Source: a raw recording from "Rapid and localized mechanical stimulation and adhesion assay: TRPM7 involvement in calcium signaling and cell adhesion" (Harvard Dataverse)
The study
The authors vibrate a soft gel beside single human umbilical vein endothelial cells (HUVECs) with a glass probe and record intracellular calcium. One series varies the gel coating; another compares siRNA against the ion channel TRPM7 with non-targeting siRNA.

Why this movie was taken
It is one of many recordings, not selected for what it shows, from the non-targeting (control) siRNA group, given siRNA 2 days earlier. Cells sit on fibronectin-coated 20 kPa polyacrylamide at 37 C and express the ECFP/YPet Cameleon calcium sensor. Left: DIC. Right: same field, YPet/ECFP ratio (higher = more calcium), log colour scale: blue <=1.5, cyan 2.0, green 2.7, yellow 3.7, red >=5. Brightness follows sensor fluorescence; colour in dim areas is unreliable. 40x widefield; pixel size not recorded (about 0.4 µm, inferred). 24 unevenly spaced frames: 0, 13, 43, 73, 103, 133, 163, 193, 269, 274, 280, 285, 290, 296, 301 s, then every 30 s to 571 s. The stimulus (about 207 Hz, brief, probe about 6 µm from the cell edge) fell in the unfilmed gap between frames 8 and 9 (193-269 s); probe position is not logged. Fluorescence was smoothed, background-subtracted and channel-aligned; no bleach or drift correction.

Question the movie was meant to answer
Does the calcium ratio differ before and after the vibration, and if so where, when and for how long?

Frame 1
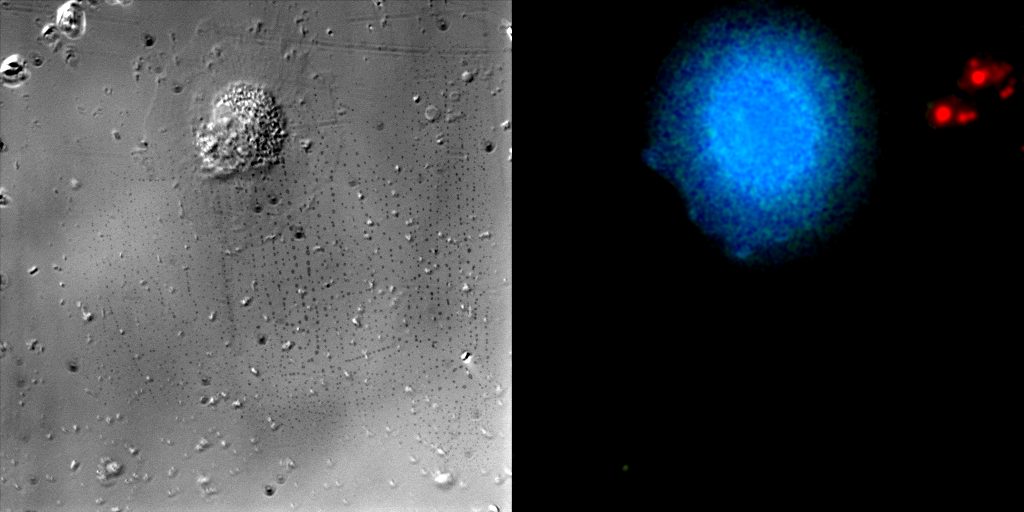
This is a single human endothelial cell with its TRPM7 expected to be intact, since it received only non-targeting siRNA. Endothelial cells keep cytosolic calcium low, near 100 nM in other work, by pumping it out across the plasma membrane and into the ER. Opening mechanosensitive channels, or releasing ER stores through IP3 receptors, can raise it within seconds. Cameleon reports this when calcium-bound calmodulin folds onto its partner peptide, bringing ECFP and YPet closer and raising FRET. The cell grips the fibronectin-coated gel through integrins, so vibrating the gel should tug on its adhesions and actin. The test is whether that force is converted into calcium entry or release.

At present the cell is quiet and well spread. The ratio is uniformly low, roughly 1.6 to 1.8, with no hot spot or wave. Organelles crowd into a thick, granular centre, while sensor fluorescence extends well beyond it into a thin lamella that DIC barely resolves. One margin bows inward between small protruding points, probably contractile actin arcs strung between adhesions. The high-ratio clumps away from the cell coincide with particles in DIC, so they are probably autofluorescent debris, not calcium signals.

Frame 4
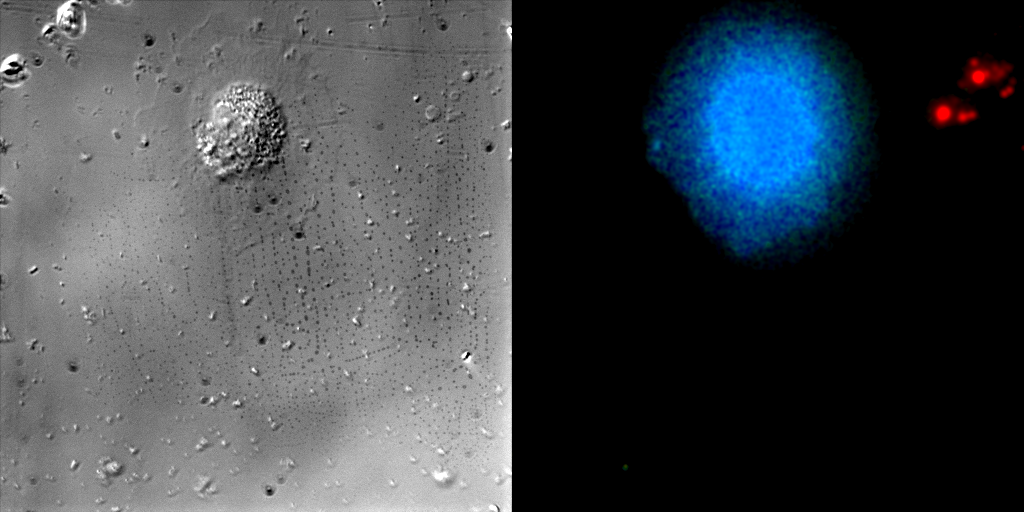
The cell is holding resting calcium while its edge keeps remodelling. Cameleon's ratio stays near 1.75 through the thick centre in all four frames up to 73 s, with only pixel-scale flicker. No wave or lasting local rise crosses the cell, so pumps and leak appear balanced and there is no sign of spontaneous ER release. A spike shorter than the 13 to 30 s between frames could be missed.

The inward-bowed margin does change: its bow is about 4 µm deep at 13 s and about 2 µm by 73 s. Most of this comes from the upper anchor, whose tip withdraws about 2 µm and shortens the span, while the margin between the anchors advances by half a micrometre at most. Just beyond that anchor the opposite happens: a short stretch of lamella pushes outward by 2 µm or more, probably by actin polymerisation, and the small knob now lies slightly inside the edge, perhaps as a ruffle folding back. The organelle-rich centre has also become rounder along its lower border. These shifts occur without a detectable calcium change, so later edge movement alone should not be taken as a response to vibration.

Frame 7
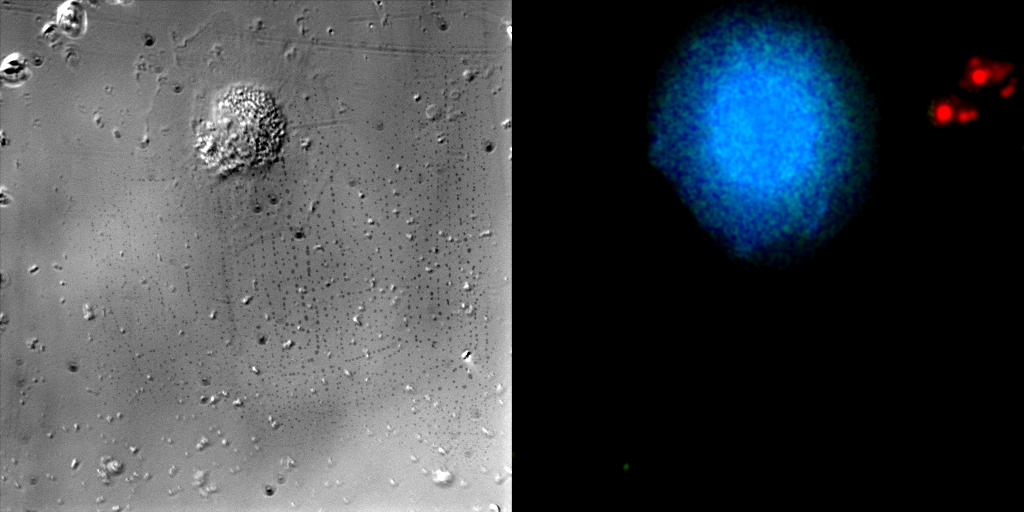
The cell is still holding resting calcium. By the recording schedule these frames run from 73 to 163 s, all before the stimulus, and Cameleon's ratio stays near 1.75 throughout the thick centre. The small greenish-blue variations in the lamella change place from frame to frame where sensor signal is weak, so I do not read them as local calcium entry.

The edge remains mechanically active, but in different places. The margin between the two anchors hardly moves, keeping a shallow bow of about 2 µm. Just beyond the upper anchor, the lamella that had pushed outward rears up at 103 s as a thick, curved ridge in DIC and then draws back by several micrometres by 163 s. The ridge follows the limit of the sensor signal, so it is most likely the cell's own edge lifting into a ruffle, a common outcome when a new protrusion fails to form lasting adhesions. Meanwhile a lobe of the lower margin, on the far side from that anchor, advances by about 2 to 3 µm. Protrusion and withdrawal are therefore running side by side at resting calcium.

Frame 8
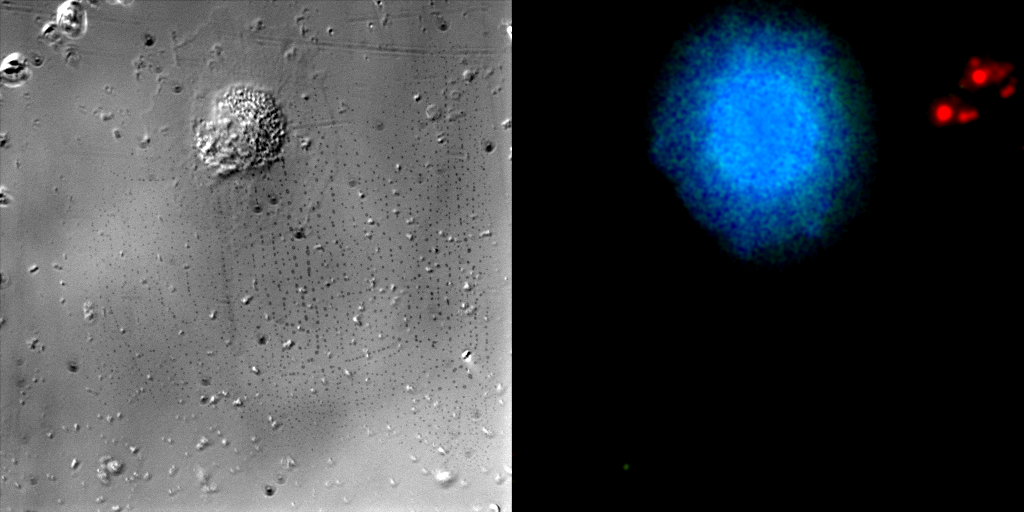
The cell ends its unstimulated baseline with resting calcium intact. By the recording schedule this frame is 193 s, the last before the vibration, and Cameleon still reads about 1.75 across the thick centre. The faint greenish tint along the lamella farthest from the two anchors lies where sensor signal is dimmest and partly outside the sharp cell edge, as out-of-focus light, so it is not good evidence of calcium entry. Over roughly three minutes, pump extrusion and ER uptake have probably kept pace with leak, with no sampled sign of spontaneous release. A lasting rise at 269 s would therefore stand out, although a brief one could begin and end in the unfilmed gap.

The cell keeps shifting its weight around the periphery. The margin between the anchors stays nearly straight, while the lower lobe of the opposite margin advances about another micrometre, a small continuing protrusion without a calcium signal. The granules at the lower side of the centre have shifted a little, probably through ordinary cytoskeletal and organelle movement.

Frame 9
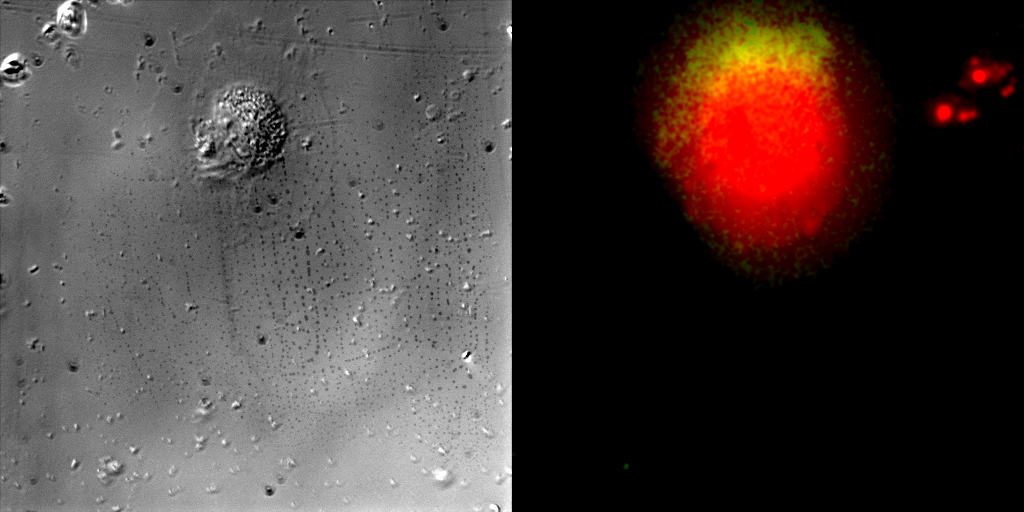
The cell has moved from rest to a massive calcium rise. By the recording schedule this is 269 s, the first frame after the vibration, and Cameleon's ratio has gone from about 1.75 to 5 or more, the top of the scale, across most of the thick centre and lower lamella. The gel features stay in place and a faint distant particle keeps its ratio, so an optical change is unlikely.

The rise is uneven: the upper margin reads only about 3.8, where sensor signal is bright enough to trust. That side may be lagging behind a spreading wave or recovering sooner; one frame cannot say which, and the onset was unfilmed. In earlier work with this kind of stimulus, most HUVECs responded cell-wide; chelating external calcium abolished most responses, while thapsigargin or a phospholipase C inhibitor left mainly local ones, pointing to entry through stretch-activated channels amplified by IP3-driven ER release (PMC3203865). The same sequence is plausible here, but a leak through strained or wounded membrane would look similar.

The centre has also been rearranged, with parallel folds along its lower border, probably from calcium-driven myosin contraction or direct deformation by the vibration. The anchor knobs are no longer distinct in the broader sensor outline.

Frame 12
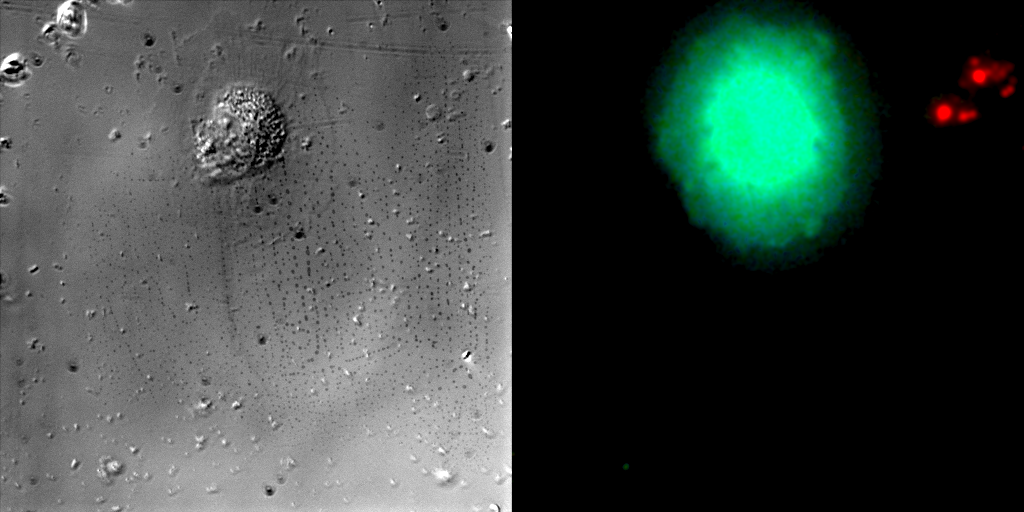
The cell is clearing its calcium load quickly. By the recording schedule these frames are 269, 274, 280 and 285 s, and Cameleon's ratio in the thick centre falls from about 5 or more to about 3.4, 2.6 and then 2.2. That is most of the way back within 16 s, but still above rest. A faint distant particle keeps its ratio, so the fall belongs to the cell.

The upper margin follows a different course at first. Between 269 and 274 s it drops only from about 3.8 to 3.6, losing a tenth of its excess over rest while the centre loses about half or more, so by 274 s it reads slightly above the centre. From then on the excess halves about every 5 to 6 s everywhere. A side that had simply started recovering sooner should have stayed below the centre, so the upper margin more probably received calcium later and was near its peak between these two frames. A slower start to clearance there could look similar. In another control cell of this series the far side was still rising for about 20 s after the first frame.

Entry or release has evidently subsided by 274 s, letting SERCA and plasma-membrane pumps, perhaps with mitochondria, dominate. A large persistent membrane wound is now less likely, though a small, quickly resealed one remains possible. The folds along the centre's lower border soften over the same seconds.

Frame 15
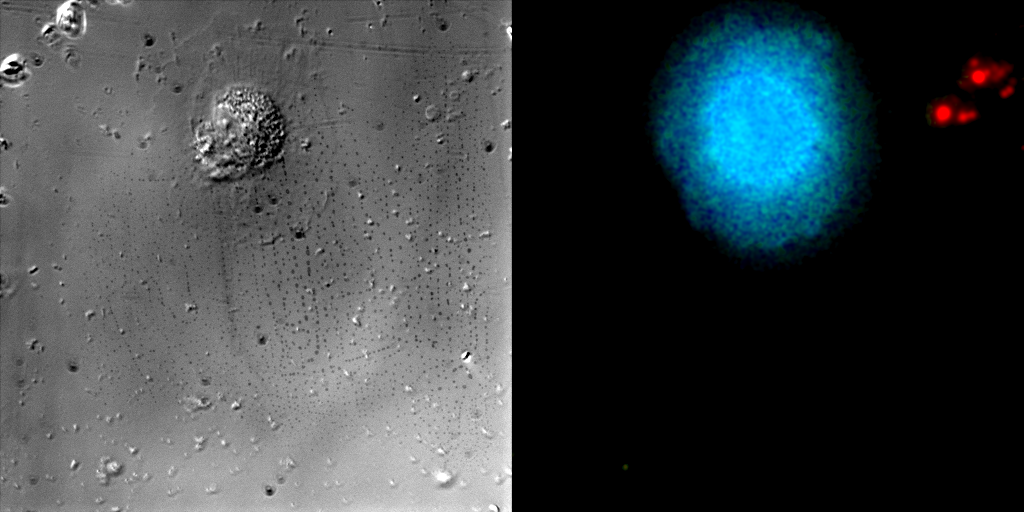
The cell has almost finished restoring resting calcium. By the recording schedule these frames are 285, 290, 296 and 301 s, and Cameleon's ratio in the thick centre falls from about 2.2 to 2.0, 1.9 and then just under 1.9, still about 0.1 above rest. The fall slows as it nears baseline: the excess over rest halves roughly every 6 to 8 s, as expected when SERCA and plasma-membrane pumps work against a shrinking load. Cameleon's own calcium unbinding may add some lag, so true clearance could be faster.

The lamella falls alongside the centre, with no rebound, second wave or lasting hot spot. The upper middle of the centre reads slightly below its left part, but the same faint pattern was present before the vibration, so it is not a feature of recovery. Such steady recovery makes sustained entry or an open wound still less likely, but does not identify the source of the rise.

The creases along the lower border of the organelle-rich centre remain, and a thin ridge reappears in DIC along the lower margin by 301 s, probably the lamella beginning to ruffle again as calcium nears rest.

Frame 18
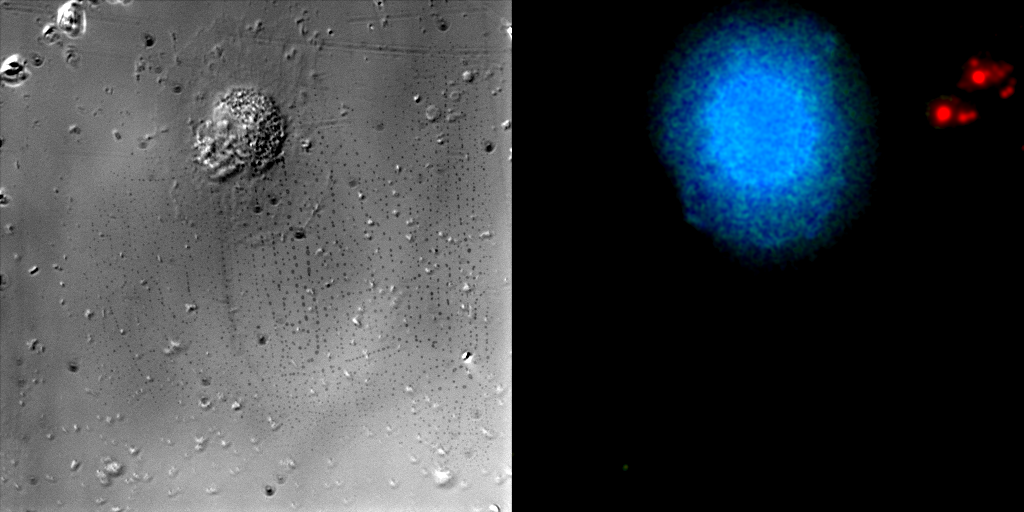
The cell has finished restoring resting calcium and is holding it, but its edge is now on the move. By the recording schedule these frames are 301, 331, 361 and 391 s. Cameleon's ratio in the thick centre slips from just under 1.9 to within about 0.02 of rest by 331 s, and is indistinguishable from it by 391 s. The lamella settles with it, and I see no second wave, oscillation or lasting hot spot. Pumping and leak are probably balanced again. The response therefore looks like one transient, with no sampled sign of prolonged store-operated entry or repeated IP3-driven release.

Ruffles line the lower margin in DIC, strongest at 331 s and thinner by 391 s, so actin-driven protrusion is active there. A small knob stands out near the lower end of the bowed margin from 331 s. On the side of the upper anchor the cell does the reverse: its edge withdraws about 3 µm over the 90 s, and by 391 s a thin thread links it to the place where the anchor stood, most likely a retraction fibre still stuck to the gel. Actomyosin tension has probably overcome adhesion on that side. The withdrawal continues at resting calcium, so raised calcium is not needed to sustain it, although the earlier transient may have set it off. The creases in the organelle-rich centre also outlast the calcium signal.

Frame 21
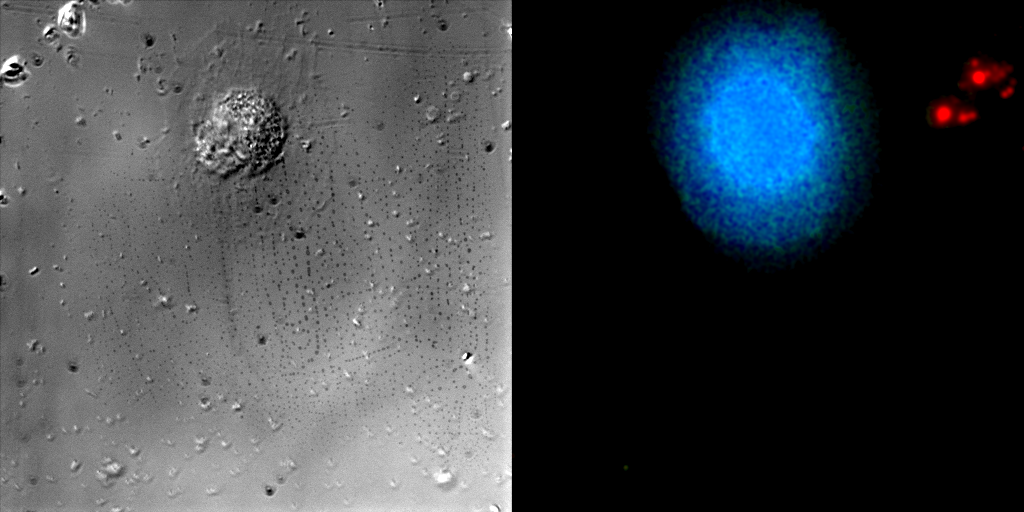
The cell is holding resting calcium while one side of it retracts. By the recording schedule these frames are 391, 421, 451 and 481 s, and Cameleon's ratio across the thick centre stays near 1.77, as before the vibration. The upper middle of the centre again reads marginally below its surroundings, as it did at rest. With no second rise more than three minutes after the vibration, pumping and leak still appear balanced; brief spikes between samples could be missed.

The margin beside and beyond the upper anchor draws in by a further 3 to 5 µm, and the lamella behind it dims as it thins or empties. The thread linking it to the old anchor site lengthens, as expected if a retraction fibre is being pulled out between a stuck adhesion and a shrinking lamella. Actomyosin pulling against weakened adhesions is the likely cause, though neither is labelled.

The lower knob is prominent at 391 s, flattens by 421 s and is nearly absorbed into the margin by 451 s, while the indentation above it fills out, so the lamella is locally remodelling there rather than retracting. The organelle-rich centre keeps rearranging its granules, and the dark cleft at its lower border persists.

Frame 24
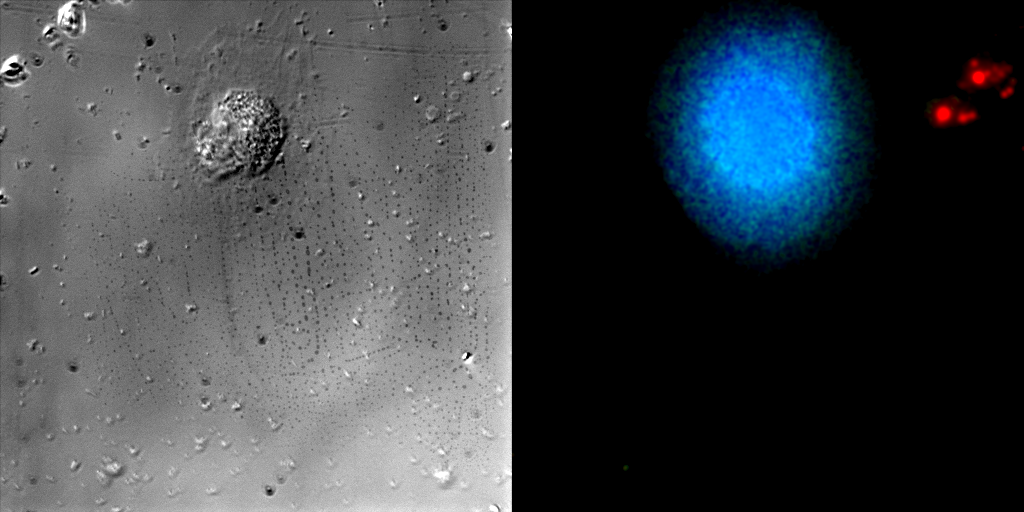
The cell ends the recording at resting calcium, still slowly retracting. By the recording schedule these frames are 481, 511, 541 and 571 s, and Cameleon's ratio stays near 1.77 across the thick centre, with no second rise or lasting hot spot. The upper middle still reads marginally below the left and lower parts. Because this was already so before the vibration and does not spread, it may reflect organelle or nuclear position or imperfect background correction rather than calcium signalling.

The margin on the upper-anchor side creeps in another 2 to 3 µm, bringing its withdrawal to about 8 µm since calcium neared rest at 301 s, with the thread to the old anchor site still in place. The margin between the anchors is now smooth, without its knobs. The organelle-rich centre continues to rearrange and keeps its dark cleft, and its granularity is not clearly different from before the vibration.

Overall, the cell went from a steady baseline to one cell-wide transient, lower and probably later at the upper margin, that had mostly cleared by 285 s and was essentially at rest by about 331 s, followed by a slow one-sided retraction. The timing supports a response to vibration, but the unfilmed onset hides its origin and true peak. One control cell cannot separate channel entry, store release and brief membrane injury, or show whether TRPM7 is needed.

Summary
A resting endothelial cell keeps cytosolic calcium low by balancing leak against plasma-membrane pumps and ER uptake. Channel opening, store release or membrane injury can overwhelm that balance within seconds. From 0 to 193 s this cell held a steady Cameleon ratio near 1.75, while its edge protruded, ruffled and withdrew by a few micrometres in different places.

At 269 s, the first frame after vibration, calcium was high throughout the cell. The ratio was 5 or more across most of the thick centre and lower lamella but only about 3.8 at the upper margin. Removal then outpaced supply: the centre fell to about 3.4 at 274 s, 2.6 at 280 s, 2.2 at 285 s and just under 1.9 at 301 s. The upper margin barely fell before 274 s, then cleared at the same pace as the rest. The cell was within 0.02 of rest by 331 s and stayed there to 571 s. From about 301 s the margin on the upper-anchor side withdrew about 8 µm, leaving a thread that is probably a retraction fibre. Folds appeared in the organelle-rich centre after the vibration and softened within seconds.

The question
Partly answered. The ratio clearly differs: it is near 1.75 in all eight frames before vibration (0 to 193 s) and 5 or more at 269 s. The rise is cell-wide, strongest in the centre and lower lamella and lower at the upper margin. It is mostly gone by 285 s and essentially gone by about 331 s, so at least 30 s of elevation was filmed.

The 193 to 269 s gap hides the onset, true peak, starting site and total duration. Timing supports a response to vibration, and three other control cells of the series also show raised calcium after it, but weaker: one only locally, one as a gradient whose far side kept rising for about 20 s. A coincidental spontaneous transient cannot be excluded, since another cell of the series (TRPM7 siRNA) showed a local rise before its vibration. The source of the calcium and the role of TRPM7 remain untested here.

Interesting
1. The upper margin was lower at 269 s yet lost only a tenth of its excess by 274 s, while the centre lost about half or more; afterwards both halved every 5 to 6 s. The calcium rise probably reached that side last, which would place the source nearer the lower side; slower early clearance there is an alternative. Confidence: high in the difference, moderate in the lag. Test: film through the stimulus at high speed, log the probe position and stimulate from opposite sides.

2. The margin on the upper-anchor side retracted about 8 µm over the last four and a half minutes, mostly at resting calcium. The transient may have triggered slow contraction or adhesion loss, or this may be ordinary edge turnover, since smaller movements preceded the vibration. Confidence: high in the retraction, low in its cause. Test: image labelled actin and adhesions with BAPTA or a myosin inhibitor, and compare with unstimulated cells filmed as long.

3. Calcium recovered quickly and almost uniformly, with no sampled plateau or second rise. Entry probably stopped early, with pumps dominating and little prolonged store-operated entry; a quickly resealed wound would also fit. In earlier work on this kind of stimulus, cell-wide responses needed both external calcium and IP3-driven ER release (PMC3203865). Confidence: high in the recovery, moderate in this reading. Test: repeat in calcium-free medium, with SERCA or IP3-receptor inhibition, and with a membrane-impermeant dye.

